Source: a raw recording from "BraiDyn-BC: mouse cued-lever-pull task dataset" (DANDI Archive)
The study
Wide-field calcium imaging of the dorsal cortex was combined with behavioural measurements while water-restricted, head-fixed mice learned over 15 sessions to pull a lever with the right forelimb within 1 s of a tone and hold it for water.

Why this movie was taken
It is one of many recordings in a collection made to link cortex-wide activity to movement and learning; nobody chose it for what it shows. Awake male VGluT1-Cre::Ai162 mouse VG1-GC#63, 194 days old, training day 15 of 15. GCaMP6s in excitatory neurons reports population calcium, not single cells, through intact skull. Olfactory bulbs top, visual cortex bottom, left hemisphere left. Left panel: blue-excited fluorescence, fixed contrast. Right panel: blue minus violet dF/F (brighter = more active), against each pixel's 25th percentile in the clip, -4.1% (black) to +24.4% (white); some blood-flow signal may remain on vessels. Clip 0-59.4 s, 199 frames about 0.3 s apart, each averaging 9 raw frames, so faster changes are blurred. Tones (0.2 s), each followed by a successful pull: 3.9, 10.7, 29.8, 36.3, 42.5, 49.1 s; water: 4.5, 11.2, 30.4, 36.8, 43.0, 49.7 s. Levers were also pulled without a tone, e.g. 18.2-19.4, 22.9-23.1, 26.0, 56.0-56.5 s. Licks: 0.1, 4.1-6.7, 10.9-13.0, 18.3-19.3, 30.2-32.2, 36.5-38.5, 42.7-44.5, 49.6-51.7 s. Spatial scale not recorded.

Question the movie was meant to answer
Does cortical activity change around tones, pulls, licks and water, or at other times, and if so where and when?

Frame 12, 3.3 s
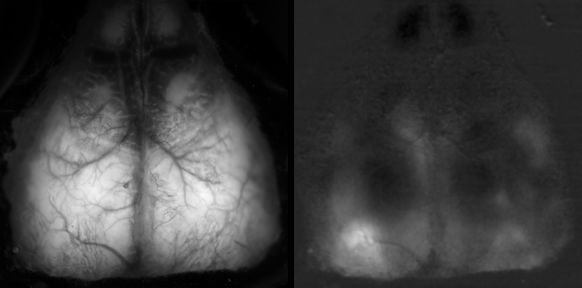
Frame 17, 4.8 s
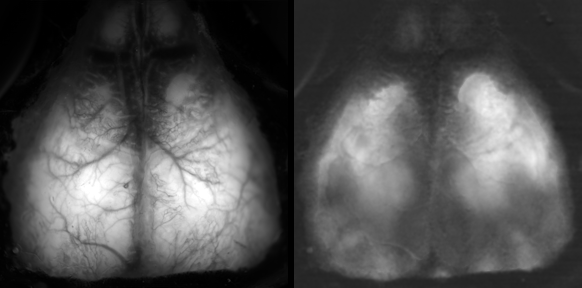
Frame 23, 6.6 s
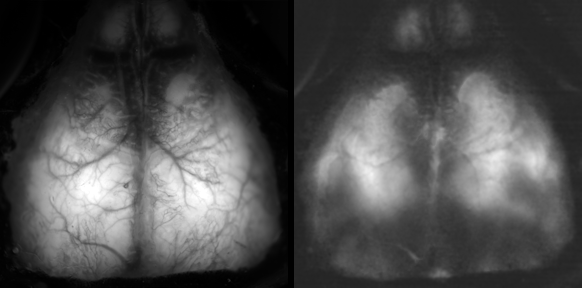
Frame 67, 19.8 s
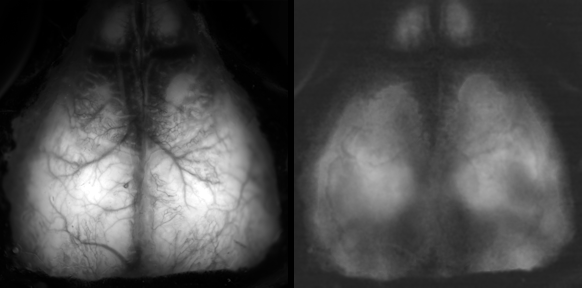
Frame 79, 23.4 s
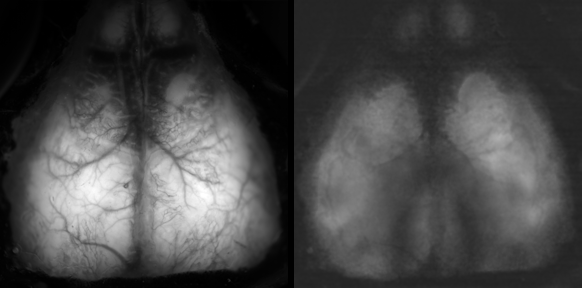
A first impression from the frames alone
Posterior and midline cortex stirs before all six tones, so the trained mouse may be timing the cue. Frames and notes: a visual, retrosplenial or medial frontal rise comes within about 1 s before every tone: left visual at 3.0 s (tone 3.9) and 9.9 s (10.7), medial frontal and paired posterior foci at 28.8 s (29.8), weak right visual at 36.0 s (36.3), retrosplenial at 42.0-42.3 s (42.5), and visual, lateral and retrosplenial at 48.3-48.9 s (49.1). Inference from logged times: the 10.7 s tone follows lever release at 6.8 s by 3.9 s, and the 29.8 s tone follows the brief 26.0 s pull by about 3.8 s. A lever-quiet requirement could therefore make the tone predictable. The uncued pull at 22.9 s comes about 3.5 s after the 19.4 s release, as a premature response might. Alternatives: an unlisted trial-start signal (light, click), spontaneous activity that is simply easier to see in quiet periods, or arousal rising after stillness. The areas differ between trials, and similar events occur without a tone, so chance is a real possibility.

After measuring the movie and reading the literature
Cortex stirs before tones, in one movie only
In this one-minute clip of a trained mouse, patches of the brain surface brighten before all six tones, mostly about 3 seconds after the mouse lets go of a lever, but the patches differ each time, similar flashes come before two pulls without a tone, and none of five other movies shows the same build-up.

What counts against the idea comes first. The build-up before tones is seen in 1 of 6 movies. Two other mice on day 15 lack it (late above early in 8 of 15 waits), and in this clip it loses significance if the last frame of each wait is dropped (P = 0.056). The decisive test, all 177 trials with face and pupil video, could not be run.

The brightening itself is real. In frames that end by tone onset, some part of visual, midline or frontal cortex rises before 6 of 6 tones. Three rises are clear: left visual cortex 2 to 10% and 0.6 to 8%, then paired posterior foci with medial frontal cortex. Two are weak and confined to the last clean frame; one is broad. The same changes are in raw blue fluorescence. Averaging nine frames smears by 0.3 s at most, so it cannot explain events 0.65-0.85 s before three tones, but could touch the weak one at 36.0 s.

The suspected rule is correct, and the paper states it: the next tone comes 3-4 s after a trial, and a pull restarts the wait. All six tones fall 3.3-3.9 s after the last release. So nearness to tone and time since release are almost one variable.

Here activity does rise late in the wait: in 8 of 8 waits, P = 0.006, stable when any one wait is left out. But two of those eight ended without a tone in the clip. Limb and frontal cortex rise as well. Maps before tones correlate at 0.21, inside the range for arbitrary quiet moments, while evoked maps correlate at 0.82. Events also precede both uncued pulls that followed a comparable wait, at 22.9 and 26.0 s.

Some results favour learning. The same mouse on days 3 and 8 shows late above early in 9 of 14 waits, less than on day 15 (P = 0.0008), and late pre-tone frames are active more often than other late frames, 11 of 18 against 2 of 7. Waits are not independent animals, and one minute per session may simply differ.

My reading, inferred, is that ongoing events tied to arousal or small movements reappear as the mouse nears its next action, when the tone is due. Their form fits known ongoing activity, the nearest paper (PMC6510533); the source links visual and retrosplenial traces to pupil; passive mice show that ramps can reflect elapsed time. What is left as new is only the timing after release, in one clip. Cue expectation stays possible, at about one in nine. I found no report of release-timed pre-tone activity in this task.

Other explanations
1. Learned expectation of cue time (about 13%).
FOR: wait of 3-4 s, reset by any pull; 6 of 6 tones fall 3.3-3.9 s after last release; largest event 2.95-3.25 s after release before 5 of 6 tones; absent in the same mouse on days 3 and 8.
AGAINST: absent in 2 of 2 other day-15 mice (which earned 58 and 59 rewards against 148); place varies; loses significance without the last frame (P = 0.056); the 2 pull-ended waits here do not differ from tone-ended (P = 0.35 max, 0.47 mean).

2. Elapsed time or recovery after the last pull, without prediction (about 10%).
FOR: elapsed time and nearness to tone are almost one variable here.
AGAINST: several events are brief and local and fall before the tone; rise survives decay removal.

3. Chance (about 14%).
FOR: one clip, 8 waits, post-hoc regions, 6 movies tested, last-frame dependence, variable sites.
AGAINST: 8 of 8 waits, P = 0.006, leave-one-out stable.

4. Hidden apparatus signal (about 2%). Source describes darkness and trial start defined by the tone; places and latencies vary. Task code not checked.

5. Imaging, blood-flow or averaging artefact (about 1% as the whole cause). Rises of several percent within 0.3 s, local, present in raw blue. The 9-frame average can smear by 0.3 s only; it could affect the last frame before tone 36.3 but not events 0.65-0.85 s before three tones. The 25th-percentile baseline is one constant per pixel and cannot make timing. The one-minute excerpt can make chance look like a rule.

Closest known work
Nearest: PMC6510533 (opened, passages): bilateral ongoing fluctuations strongest near the midline and weakly bilateral in monocular visual cortex, widefield, mice in a task. Same: midline and one-sided visual events. Differs: not aligned to cue time. Left as new: only the late-in-wait timing after lever release, seen in 1 of 6 movies.

PMC12307678 (opened): the source. Lever-reset rule and pull-aligned activity; no tone-expectation analysis in the passages read.

PMC8186564 (opened, passages): widefield in mice withholding movement; temporal expectation modulates motor-cortex responses to visual evidence. Differs: modulation of stimulus responses, not events before an auditory cue.

PMC13496207 (opened, passages): two-photon in visual/parietal cortex; pre-stimulus ramps exist in naive mice and reflect relaxation from the last stimulus. Same confound of elapsed time with prediction. Differs: passive stimuli, single cells.

PMC9671502 (opened, passages): widefield before self-initiated lever pulls; activity across cortex predicts pulls seconds ahead, visual cortex least. Differs: no cue.

PMC7673548 (opened, passages): human visual cortex, task-timed response independent of visual stimulation and linked to arousal; cites anticipatory haemodynamic signals in macaque. Different signal and species.

PMC13738511 / PMC13746218 (opened, abstract only): cortex-wide rotational mode whose phase at a randomly timed cue predicts a lever pull. Similar task; its dataset could not be confirmed.

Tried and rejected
Decay-uncorrected rise test: rejected, about 90% of quiet windows pass.

Quiet-frame null: P = 0.007 including pre-tone windows, 0.00005 excluding them. Not relied on: quiet frames lie earlier after release and overlapping windows are not independent.

Tone- against pull-ended waits across six movies: P 0.01-0.27 by metric and subset; main movie alone 0.29-0.47 with 2 pull-ended waits; not decisive.

Trimming the end of each wait: dropping the last frame P = 0.056, the last two P = 0.21. This also removes the latest, most informative frames, so it weakens the claim without showing leakage.

Main against other movies by wait: P = 0.0008 against the same mouse's earlier clips, 0.0004 against two other day-15 mice, below 0.0002 against all five. Waits within one clip are not independent animals, so this shows the clip is unusual, not that training did it.

Common pre-tone map: not found. Blood-flow subtraction as source: rejected by raw blue.

